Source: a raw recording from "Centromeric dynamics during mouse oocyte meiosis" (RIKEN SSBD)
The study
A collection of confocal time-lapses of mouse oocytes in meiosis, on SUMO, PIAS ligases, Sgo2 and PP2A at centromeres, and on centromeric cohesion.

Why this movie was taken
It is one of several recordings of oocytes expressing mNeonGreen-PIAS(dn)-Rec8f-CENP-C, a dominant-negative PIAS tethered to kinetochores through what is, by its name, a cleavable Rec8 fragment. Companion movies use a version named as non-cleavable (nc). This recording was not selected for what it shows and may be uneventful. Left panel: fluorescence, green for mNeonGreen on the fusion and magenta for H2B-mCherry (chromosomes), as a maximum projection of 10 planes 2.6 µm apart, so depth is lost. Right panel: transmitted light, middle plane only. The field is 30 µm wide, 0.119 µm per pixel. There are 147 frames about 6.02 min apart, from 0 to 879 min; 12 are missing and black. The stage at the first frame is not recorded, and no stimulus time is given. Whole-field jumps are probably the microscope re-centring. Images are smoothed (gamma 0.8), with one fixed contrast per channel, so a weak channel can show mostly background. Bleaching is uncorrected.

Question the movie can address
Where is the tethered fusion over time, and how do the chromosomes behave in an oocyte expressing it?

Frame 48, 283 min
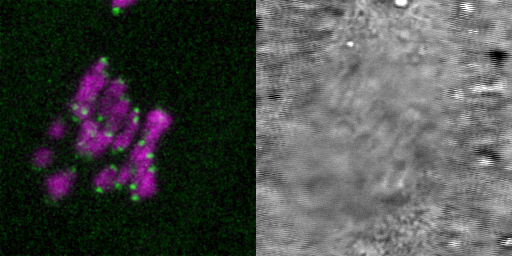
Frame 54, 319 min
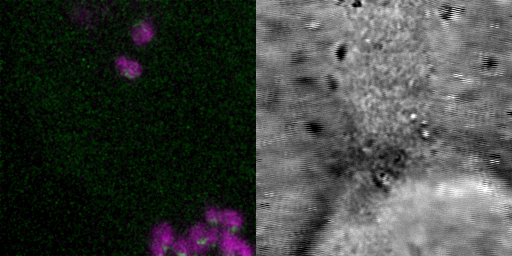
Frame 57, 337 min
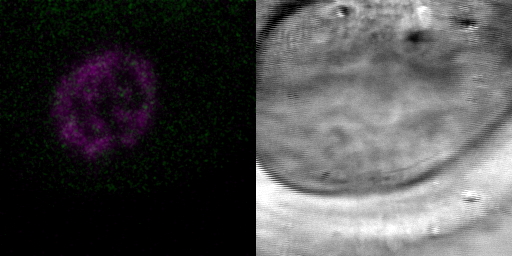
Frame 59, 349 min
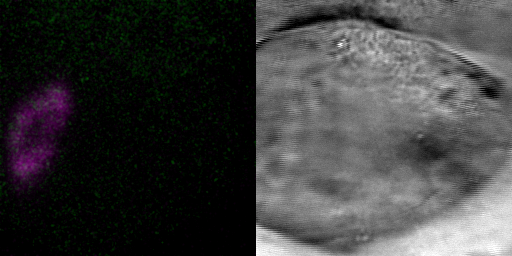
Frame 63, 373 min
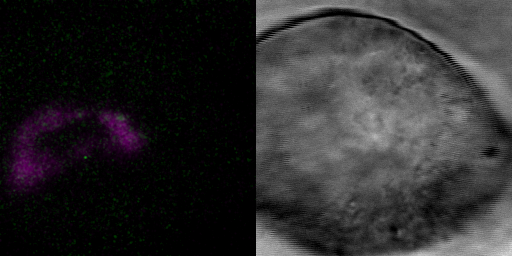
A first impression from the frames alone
Anaphase I may have begun before the spindle reached the cortex, giving an oversized polar body. Seen: no cell margin is visible in the 30 µm transmitted-light field around the bivalents up to 301 min. From 319 min a deep indentation appears between the sets, and one set ends in a rounded cell about 30 µm across, very large for a first polar body. Known: the spindle normally migrates to the cortex before anaphase, and division from a more central spindle gives larger polar bodies. Inference: early anaphase and unfinished migration may be one event, with the early clock producing the unusual division. The earlier notes treat the two separately.

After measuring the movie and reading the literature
Egg cell buds off an oversized polar body
In this mouse egg the chromosomes separated about five hours into division, with no cell edge in view, and one set ended in a lobe about 30 micrometres wide; two sister eggs that divided two to three hours later also made lobes about that wide, so early timing is not needed to explain it, though the cause was not tested.

What cannot be tested comes first. The distance from spindle to cortex needs a wider field, a z-stack or a spindle marker, and none exists here. No normal-sized polar body was measured for comparison, and no oocyte without the fusion is in the set. Cause is therefore untested.

The first reader's description holds. In L31 the nucleus broke down by frame 3 and the chromosome sets parted at frames 52-53 (cluster separation 8.6 then 15.8 µm), about 5.0 h later, with one chromosome still off the plate. No cell margin crossed the transmitted-light field up to frame 53. At frame 54 a deep indentation appeared, and from frame 57 one set sat in a rounded lobe 27-36 µm wide. A metaphase II-like plate later appeared in the other daughter.

The reader's chain has two links. That a poorly placed cut gives a large polar body is reasonable and published. That an early clock caused it is weakly supported. Anaphase at 5 h was seen in 1 of 5 dividing oocytes; the others divided at about 6.4, 6.9, 7.5 and 7.8 h. The lobe could be measured in only 3 of these 5, and was about 28 µm or more in all 3: L31 (5.0 h), L42 (6.9 h, short arc, range 23-34) and L46 (7.8 h, 30-36). So large lobes also follow later anaphase. This does not exclude the early clock in L31, because L46 may differ: its margin lay about 14 µm beside the plate and its sets parted along it.

Measurements against me: a 14 µm outline in nc L20, which I first used as a small polar body, does not contain the chromosomes and is withdrawn. In L46 the plate-holding daughter fits 29.5 µm in one frame and 46-52 µm in later ones, so one-plane widths are rough.

The raw data's form matters. The maximum projection hides depth, the transmitted-light image is one plane, and the field is 30 µm wide. "No margin" means little more than further than about 13 µm in that plane, while visible margins elsewhere were 12-14 µm away. A wide lobe is not produced by projection, since its outline is in transmitted light, but its width depends on the plane.

The nearest opened paper, PMC6168559, already shows near-symmetrical cleavage from central or non-perpendicular spindles, and enlarged polar bodies in 14% of mock-depleted oocytes. What remains new is one oocyte with this fusion dividing at 5 h. I give unspecific spindle placement about 55% and the early clock about 25%. The source paper was not found in open text.

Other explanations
(1) Reader's reading: anaphase at 5 h outran migration and made the large lobe. About 25% for this oocyte. For: earliest of five dividing oocytes, no margin in view, off-plate chromosome. Against: 1 oocyte; 2 of 2 later-dividing oocytes with a measurable lobe (6.9, 7.8 h) also had large ones. (2) One pole was at the cortex above or below the plane or just outside the field, and post-anaphase events failed. About 12%. For: where a margin is seen it is only 12-14 µm from the plate, close to the half-width of the field, so the test barely separates the cases. Against: the lower set at frame 53 reached the field edge with no margin in the middle plane. (3) The lobe is in the normal range for these injected, imaged oocytes, or enlarged by handling; overlaps with the main explanation, not separable because there is no uninjected control. For: 14% enlarged polar bodies in mock-depleted oocytes; DMSO gives large polar bodies (PMC4074394, abstract). (4) Fit error: about 5%; a width of 27 µm or more is directly visible in many frames. (5) Flattening or an oblique plane could change a single-plane width by some micrometres in either direction.

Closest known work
Nearest, opened by passages: PMC6168559. Same: mouse meiosis I, central anaphase gives near-symmetrical cleavage; non-perpendicular cortical spindle without protrusion also does; enlarged polar bodies in 49% of Mos-depleted and 14% of mock-depleted oocytes. Differs: inhibitors or Mos depletion, spindle imaged, no PIAS construct. Left as new: only that one such oocyte expressed this fusion and divided at 5 h. PMC7341875 (opened): large polar bodies from furrows deep in the oocyte; differs: normal pre-anaphase migration, Nampt depletion. PMC2082075 (opened): mad2+/- oocytes extrude at 497 versus 530 min after GVBD (controls 7.5-9.5 h), so 5 h is early against that strain; no oversized polar bodies in the passages read. PMC4074394 and PMC3256179 (abstracts only): DMSO or raised cAMP give large polar bodies or symmetric division.

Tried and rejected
Rechecked after the first draft: the 14 µm circle in nc L20 does not contain the chromosome set, which lies above and to the right of it, so it may be a bleb or the cap of a larger lobe; withdrawn as a polar-body size and as a contrast case. In L46 both cells beside the furrow fit similar arcs at frame 95 (lower 32.9, upper 35.2 µm); the upper set was tracked into the plate-holding daughter, which fits 29.5 µm (range 23-40) at frame 106 but 46.4 and 51.9 µm at frames 121 and 137, so single-plane widths depend strongly on the plane and L46's inequality is uncertain. Green background as a cell mask: uneven, no clear edge in L31. Short-arc fits (L44 frame 75, L31 frame 134): unconstrained, dropped. Size versus anaphase time: only 3 measurable oocytes, no correlation attempted.

